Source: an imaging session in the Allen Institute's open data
# A still picture, a restless cortex: stripe position in mouse visual cortex at the start of training

A mouse looks at vertical stripes that do not move. In its primary visual cortex one group of neurons stays active for several seconds. Then, within about a third of a second, that group gives way to another. Nothing has happened on the screen. In nearly half of the showings of vertical stripes in this session, the cortex spent some time in the pattern that normally stands for a different picture. Under horizontal stripes it never clearly did.

The likeliest reason is that these neurons care a great deal about where the light and dark stripes fall on the retina, and that the mouse keeps moving its eyes sideways. No eye record was available, so this is an inference. Sensitivity to stripe position would also help explain a second surprise. Two gratings with the same horizontal orientation recruited almost entirely different cells, and one of them left the tissue half as active as the other.

## The circuit and the experiment

Primary visual cortex receives the retinal image by way of the thalamus, whose input arrives mainly in layer 4 and passes up to layers 2 and 3. In the textbook account, simple cells respond to an oriented edge only when its light and dark sides fall in the right places. Complex cells respond to the orientation wherever the edge falls. A grating that stands still separates the two, because it holds each cell at one stripe position for seconds.

The animal was a six-month-old female whose neurons, excitatory and inhibitory alike, carried the calcium indicator jGCaMP8s, concentrated in their cell bodies. A two-photon microscope followed 3,207 neurons about 11 times a second in a patch 400 µm wide. Eight planes ran from 50 to 320 µm deep, roughly from layer 1 to the top of layer 4. Activity is given here as the percentage rise in fluorescence above a cell's baseline. Licking was the only behaviour available, so the effects of running and arousal could not be measured.

The session was the opening stage of a change-detection task. In the published protocol, a full-screen, stationary grating turns by 90° and water arrives with each turn, whatever the mouse does (Garrett and colleagues, 2020, eLife). Here there were 122 changes in 15 minutes, about one every 7 seconds, with no blank between gratings.

There were four gratings, at 0°, 90°, 180° and 270°. I call 0° and 180° vertical A and B, and 90° and 270° horizontal A and B. The members of a pair are twins: the same orientation, presumably with light and dark stripes exchanged. Both that exchange and which pair was vertical rest on display convention, since the images themselves were not available.

The mouse began licking 36 seconds in. It licked within a second of 104 of the 122 changes, typically after 0.32 seconds. Licking between changes fell from 0.72 to 0.14 licks per second over the session. Because water came with every change, this does not show that the mouse had learned to watch the screen.

The basic visual response was strong. Changes set off a burst that doubled mean activity from about 6% to 12% and ended in about half a second. Averaged over changes, 60% of the neurons took part, or about 40% when the background glow around each cell was fully discounted. In the sustained period, 2 to 5.5 seconds after a change, 84% of neurons distinguished among the four gratings.

## Under vertical stripes, activity jumps around a circle

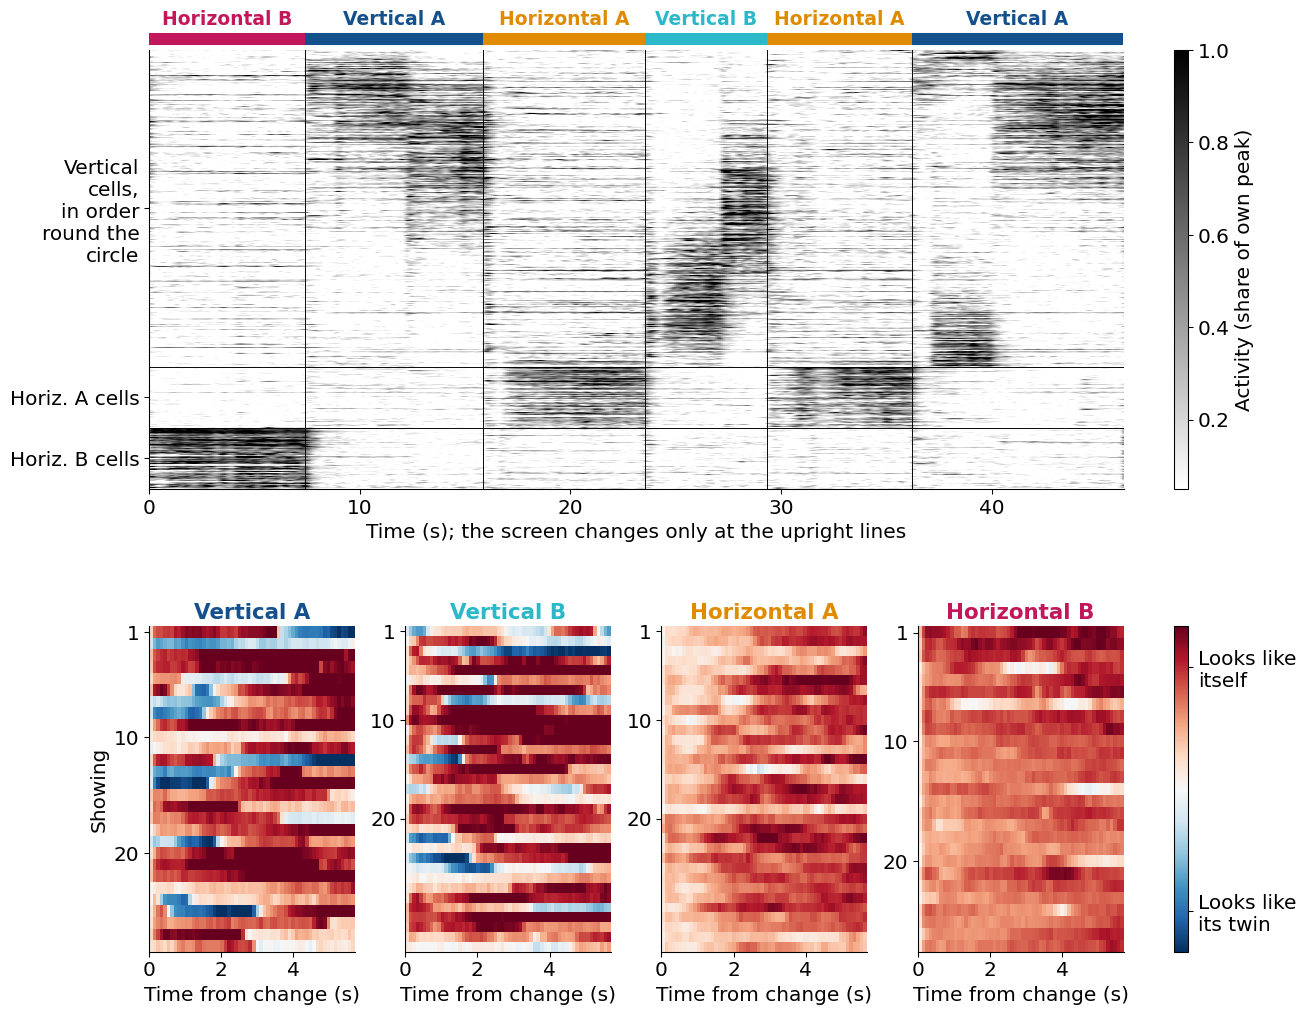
The population almost always signalled the orientation, but it confused the vertical twins. From one second after a change onwards, a single imaging frame identified the orientation 99.9% of the time, judged against patterns from other showings. It told the horizontal twins apart more than 99% of the time, and the vertical twins only 83% of the time.

The errors came in solid blocks, shown in blue in the lower panels. In 28 of 61 vertical showings, the cells adopted the twin's pattern for about half a second or more. These episodes typically lasted 1.3 seconds, and the longest lasted over 7. The count for horizontal gratings was 0 of 60. The upper panel shows the underlying behaviour: horizontal cells stay on as a block, while the active group of vertical cells is abruptly replaced in mid-showing.

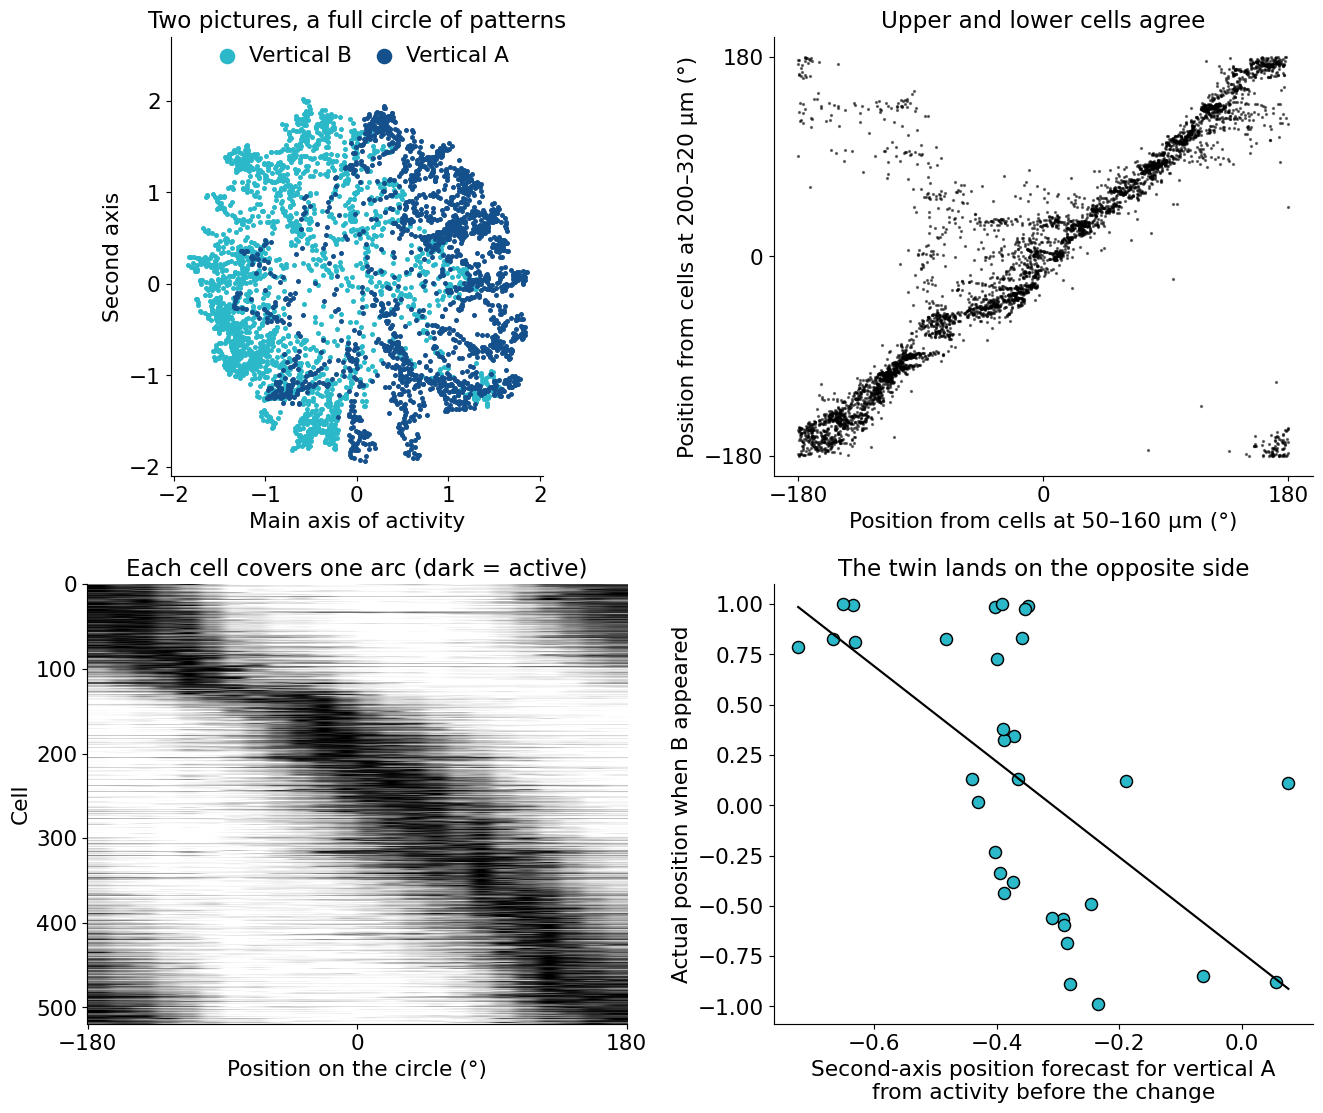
The vertical cells had many more than two states. Seen along their two main axes of variation, their patterns formed a closed circle, with vertical A mostly on one side and vertical B mostly on the other. Neighbouring patterns resembled each other all the way round. Cells above and below about 180 µm, taken separately, agreed on the momentary position to within a median of 10° of the circle, against 69° when their records were shifted in time.

Position on the circle mattered far more to a cell than which twin was on the screen. Among 481 neurons that preferred vertical stripes, the identity of the twin explained a median 4% of the variation in activity during vertical showings. Position on the circle, read from cells at other depths and tested on other showings, explained 24%. Across the whole population, 519 neurons followed the circle closely, meaning that it explained over a fifth of their variation. Each was active over an arc of about 105° and nearly silent at its worst position. Neighbouring neurons had essentially unrelated arcs.

The population moved by holding and jumping. It typically shifted only 3° in 0.4 seconds, but it made 66 jumps of more than 60°, about one for every 6 seconds of vertical viewing. Jumps came with a small population burst, about 40% of the size of the one that followed a real change.

Eye movements would produce all of this. Saccades in head-fixed mice are strongly confined to the horizontal axis (Zahler and colleagues, 2021, eLife). A sideways saccade carries vertical stripes across a cell's receptive field, while horizontal stripes merely slide along themselves. Stripes repeat, so the resulting patterns must close into a circle. If the stripes repeated every 25° of visual angle, as in the next stage of the published task, the median jump would need a gaze shift of roughly 6° or more.

This account makes a further prediction. The eye is already pointing somewhere before a vertical grating appears, and the same gaze should send the two twins to opposite sides of the circle. Activity in the last second of the preceding horizontal grating, among cells that did not follow the circle, did forecast where the population would land. A forecast learned on one vertical twin also came out reversed for the other, with correlations of −0.62 and −0.72. Something that exists before the change therefore combines with the picture just as gaze would. General arousal has no obvious reason to reverse in this way.

Brain movement is a poor explanation, since it would not spare one orientation. Nor did the jumps need licking: 32 of the 66 came more than a second from any lick. The forecast had limits, however. It worked well along only one axis of the circle, and position did not carry over from one vertical showing to the next. Without the eye video, a shift generated inside the brain is not strictly excluded.

## One horizontal grating halves the activity of the patch

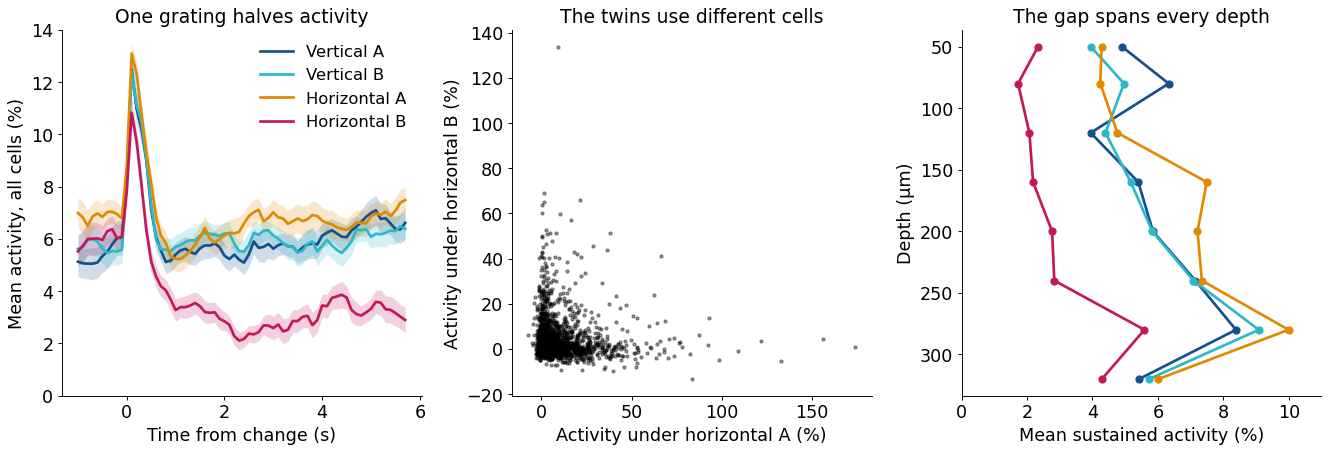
The horizontal twins, apparently little disturbed by gaze, show how little two pictures of the same orientation can share. Across cells, sustained activity under horizontal A had a correlation of 0.00 with activity under horizontal B. Separate showings of the same grating, averaged, gave 0.95 to 0.98. Of 544 neurons that either twin drove at least 10 percentage points above their blank-screen level, only 48 were driven that far by both, where two unrelated sets would share about 26. The vertical twins looked more alike on average, with a correlation of 0.58, but that is expected when each wanders into the other's territory. An average over showings would make those cells seem far more tolerant of stripe position than they are.

The horizontal twins were also unequal. Mean sustained activity was 6.7% under horizontal A and 6.0% under each vertical grating, but only 3.0% under horizontal B. That is less than under the blank screen before and after the task, which gave 4.9% and 6.4%. In all, 1,431 neurons reliably preferred horizontal A and 462 preferred B.

The gap appeared at every depth, in each quarter of the patch and in both halves of the session. It survived removal of the background glow around each cell, and estimated firing was 41% lower under B. The mouse licked equally after the two gratings, 4.4 times on average.

One candidate mechanism is a local imbalance between the pathways for light and dark. Mouse visual cortex contains domains dominated by one or the other (Tring and colleagues, 2022, Nature Communications). A patch this small views a limited part of the screen, and one twin may put the favoured brightness there. Vertical stripes passing through a whole cycle should then produce a quiet position too. Mean activity did dip to between 3% and 4% at one position on the circle, against about 8% at the busiest. Part of that dip coincided with the lapses described below, however, so the idea remains open.

## Deeper cells hold the picture more firmly

The lasting description of the picture was graded with depth. The share of neurons whose sustained activity distinguished the gratings rose from 50% at 50 µm to 83% at 160 µm and 97% at 320 µm. The gradient remained among cells with similar recording noise. The burst at a change raised fluorescence in a similar share of neurons at every depth, between 53% and 66%. Judged by estimated firing, however, its reach also grew with depth, from 23% to 57% of neurons.

Cells that followed the circle closely were absent at 50 µm. They made up 5% of neurons at 80 to 120 µm, 33% at 280 µm and 21% at 320 µm. The imbalance between the horizontal twins was greatest at middle depths: B produced 54% as much activity as A at 50 µm, 29% as much at 160 µm and 71% as much at 320 µm.

Responsiveness is known to rise from upper layer 2 towards layer 4 (O'Herron and colleagues, 2020, eNeuro). This session agrees, most consistently for sustained, position-specific activity. My guess is that cells near the thalamic input receive a steady, fairly balanced drive, which the layers above filter more severely.

## The response changes hands within seconds

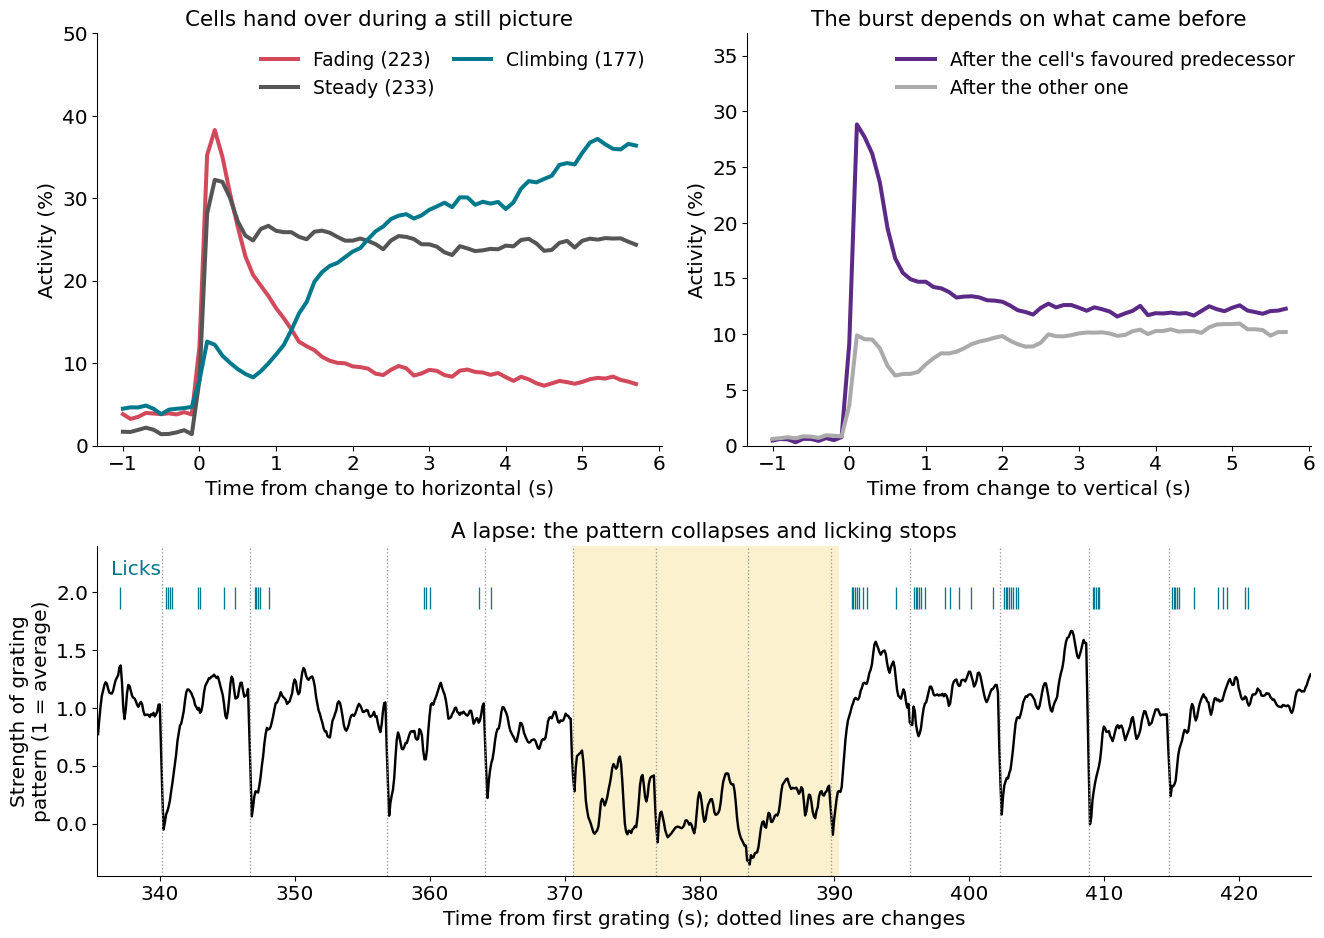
After the burst, the population mean was fairly flat, but the neurons carrying it kept changing. Of 633 cells that responded well to a horizontal grating at some point in its showing, 35% faded, 37% held steady and 28% climbed. These are divisions of a continuum, and a cell's place on it repeated across separate showings with a correlation of 0.93.

Fading cells peaked at 38% and sank to 8%. Climbing cells gave a small initial response, lingered at 9% until about one second, reached half their eventual rise at 1.5 seconds and averaged 33% late in the showing. Their estimated firing rose about 2.5-fold, which argues against a simple accumulation of calcium. Licking does not explain the delay, because it was just as clear on six showings without a prompt lick. An effect of water delivery itself cannot be excluded.

A similar mix of depressing and sensitizing cells occurs under drifting gratings, where it has been attributed to the balance of inhibition from parvalbumin and somatostatin interneurons (Heintz and colleagues, 2022, Nature Communications). The same circuit may operate here with no motion on the screen. Climbing cells would be held down by inhibition recruited at the change and then gradually released. On the session's very first grating, which followed a blank screen, they responded at once. That single showing hints that the preceding picture helps impose the delay.

The preceding picture certainly shaped the burst. Among 1,271 neurons that were quiet under both horizontal gratings, 18% responded differently to the arrival of vertical stripes depending on which horizontal twin had just left. Few differed just before the change, and the effect survived subtracting that earlier activity, so leftover calcium is not the cause. Cells chosen for this effect on half of the showings reached 28% after their favoured predecessor on the other half, and 10% after the other predecessor. From three seconds on, the two responses had nearly converged, at 12% and 10%.

About two-thirds of the affected cells responded more after the quiet horizontal B. The population's estimated firing in the burst was also 24% greater after B than after A, although peak fluorescence did not differ. The duration of the previous grating, between about 6 and 12 seconds, had no detectable effect on the size of the burst.

No elaborate memory is needed for this. When a grating turns, some parts of the screen brighten, some darken and the rest stay the same, and the old picture determines which. Inputs sensitive to local steps in brightness, together with recovery from adaptation, would make the burst describe the transition. Later activity describes the picture that remains.

## The picture sometimes weakens, but preferences last

On 28 occasions the grating's pattern fell below 30% of its usual strength for about half a second or more. These lapses totalled 44 seconds, about 6% of viewing time outside the first second of each showing. They occurred under both orientations and dimmed all eight planes. Mean activity during them was 1% or less, against 6% otherwise. The picture was not erased, since the remaining activity still identified the orientation in about 97% of frames.

The longest cluster, shaded in the figure above, lasted about 20 seconds. The mouse let three changes pass without a lick and answered a fourth late, as the pattern returned. Those changes still set off bursts in the cortex. Outside this one cluster, lapses had no reliable link to missed licks. Partial eye closure, grooming or a sharp fall in arousal could each weaken the pattern. So could a brief displacement of the brain, although the focus drifted by no more than 1.5 µm from start to finish. The recording cannot decide among them.

Licking itself left a light mark. The burst added 5.0 percentage points whether or not the mouse licked. Bouts of licking between changes raised activity in 1 to 2% of neurons and lowered it in about 3%, against 0.3% each by chance.

Through all this, the cells kept their preferences. Of 1,045 neurons with a clear preference in the first third of the session, 92% preferred the same orientation in the last third. Among horizontal cells, 95% kept the same twin, compared with 82% of vertical cells. That apparent instability probably belongs to the input, because a cell's preferred position on the circle moved by a median of only 7° between the two halves of the session. The burst did not shrink with repetition, although sustained activity fell by about a third under horizontal B and by 8 to 16% under the other gratings. Fifteen minutes of pairing with water produced no sign of wholesale retuning.

## What this means for the animal

In this one patch of one mouse, the sustained representation of a grating was stable in its tuning and very literal about the image. Cells seemed to signal a particular arrangement of light and dark, and relatively few strongly driven cells treated the two horizontal gratings as the same thing.

That bears on the task the mouse is about to learn. If the jumps are saccades, then every few seconds the animal's own eyes produce a burst and a new set of active cells, much as a rewarded change does. A downstream circuit that responded to any new pattern would raise frequent false alarms under vertical stripes. One that pooled cells all round the circle would obtain a dependable signal of orientation. Whether training builds such pooling is a question for later sessions.

